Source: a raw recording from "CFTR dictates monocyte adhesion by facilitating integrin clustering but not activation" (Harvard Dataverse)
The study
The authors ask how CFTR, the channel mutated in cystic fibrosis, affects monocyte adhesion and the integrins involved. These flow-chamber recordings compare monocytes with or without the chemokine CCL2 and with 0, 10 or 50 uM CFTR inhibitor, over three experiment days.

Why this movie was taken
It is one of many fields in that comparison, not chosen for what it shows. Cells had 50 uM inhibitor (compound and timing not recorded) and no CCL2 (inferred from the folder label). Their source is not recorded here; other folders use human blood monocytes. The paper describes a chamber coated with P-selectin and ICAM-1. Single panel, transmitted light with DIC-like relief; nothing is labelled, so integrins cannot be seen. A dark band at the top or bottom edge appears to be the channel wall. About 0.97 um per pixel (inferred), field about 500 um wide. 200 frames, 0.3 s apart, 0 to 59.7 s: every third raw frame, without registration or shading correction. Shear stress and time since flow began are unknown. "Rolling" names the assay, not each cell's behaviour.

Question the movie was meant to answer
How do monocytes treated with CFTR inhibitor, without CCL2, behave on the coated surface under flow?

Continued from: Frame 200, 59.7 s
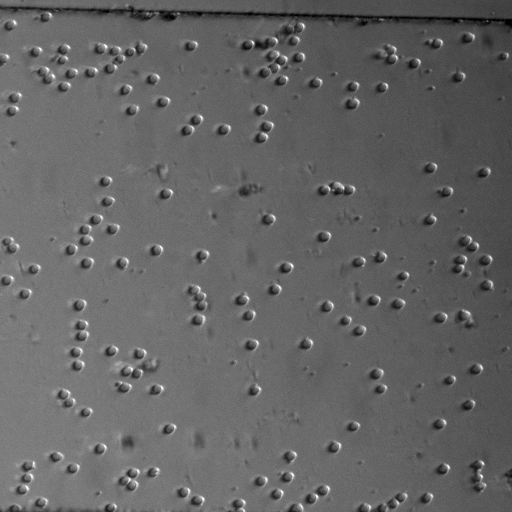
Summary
Floor bonds hold these presumed monocytes against flow without stopping them. Rapid PSGL-1–P-selectin turnover is the likely basis; the movie cannot identify the bonds. Most cells roll at about 1–4 µm/s throughout. About 90 cells can be followed for the whole minute; nearly all roll, typically covering 104–142 µm at about 2 µm/s. Individual cells burst forward, at up to about 70 µm/s, then brake, often in open space (25.8, 36.0, 51.0 s), as expected when several bonds fail and others form.

The population exchanges cells with the stream. Newcomers are caught alone (32.4 s) or beside rollers (6.9, 37.5 s), while others detach (4.8, 19.5, 49.5, 59.1 s). Some holds last only about 2 s (1.8–4.5, 22.8–24.6, 55.8–57.6 s). Unequal speeds make and break groups: a row forms by 12.6 s and buckles by 15.6 s. One right-hand cluster stays together while speeding up, stretching and folding (44–58 s). One round cell near the lower wall never moves, even with rollers packed around it (47.4 s).

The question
Partly answered. In this field, inhibitor-treated cells without CCL2 roll slowly and unevenly, with repeated capture and release. Only about 1–3% are still in any 6 s window; the one cell that stays put may be integrin-arrested or nonspecifically stuck. Comparing 0, 15.6, 30.6, 44.1 and 59.7 s shows this. Dense intervals around 4.5, 32.4 and 51.0 s show release, capture and rebinding.

Same-day fields give context. Two uninhibited fields without CCL2 look alike (about 2.0–2.5 µm/s, 0–6% still), so rolling here needs no CFTR effect to explain it. With CCL2, about 85% of cells were still in one uninhibited field and about 17% in one inhibited field, the direction expected if inhibition weakens chemokine-triggered arrest. However, another field labelled like this one, with inhibitor and no CCL2, had about 75% still, many flattened. Fields therefore vary too much for single comparisons. Integrin state, inhibitor efficacy and shear remain unknown; replicate fields at known shear are needed.

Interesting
1. Some clusters behave as flexible units. The right-hand cluster speeds up together by 50.7 s, then bends and folds without dispersing. Cell–cell bonds, perhaps L-selectin–PSGL-1, could do this; similar floor tethers could too. Confidence: moderate for the behaviour, low for the cause. Test: block L-selectin or PSGL-1 during rolling, and measure how long pairs last.

2. Rolling for a minute does not slow these cells: among about 90 followed throughout, median speed is 2.0 µm/s in the first 18 s and 2.05 µm/s in the last. In neutrophils, P-selectin alone can activate β2 integrins within 1–2 min under flow (PMC9692129), so activation here may be slower, insufficient for arrest, or inhibited. Confidence: high for the steady speed, low for the mechanism. Test: track cells for several minutes with and without inhibitor, β2-blocking antibody or Mn²⁺.

3. A strip along the flow, below the upper groups, stays almost free of cells at 0–44 s. Similar lanes appear in some other fields of the day, with and without inhibitor, so treatment is an unlikely cause; uneven coating or cell delivery could explain them. Confidence: high for the pattern, low for the cause. Test: image labelled P-selectin and ICAM-1, then reverse the flow.

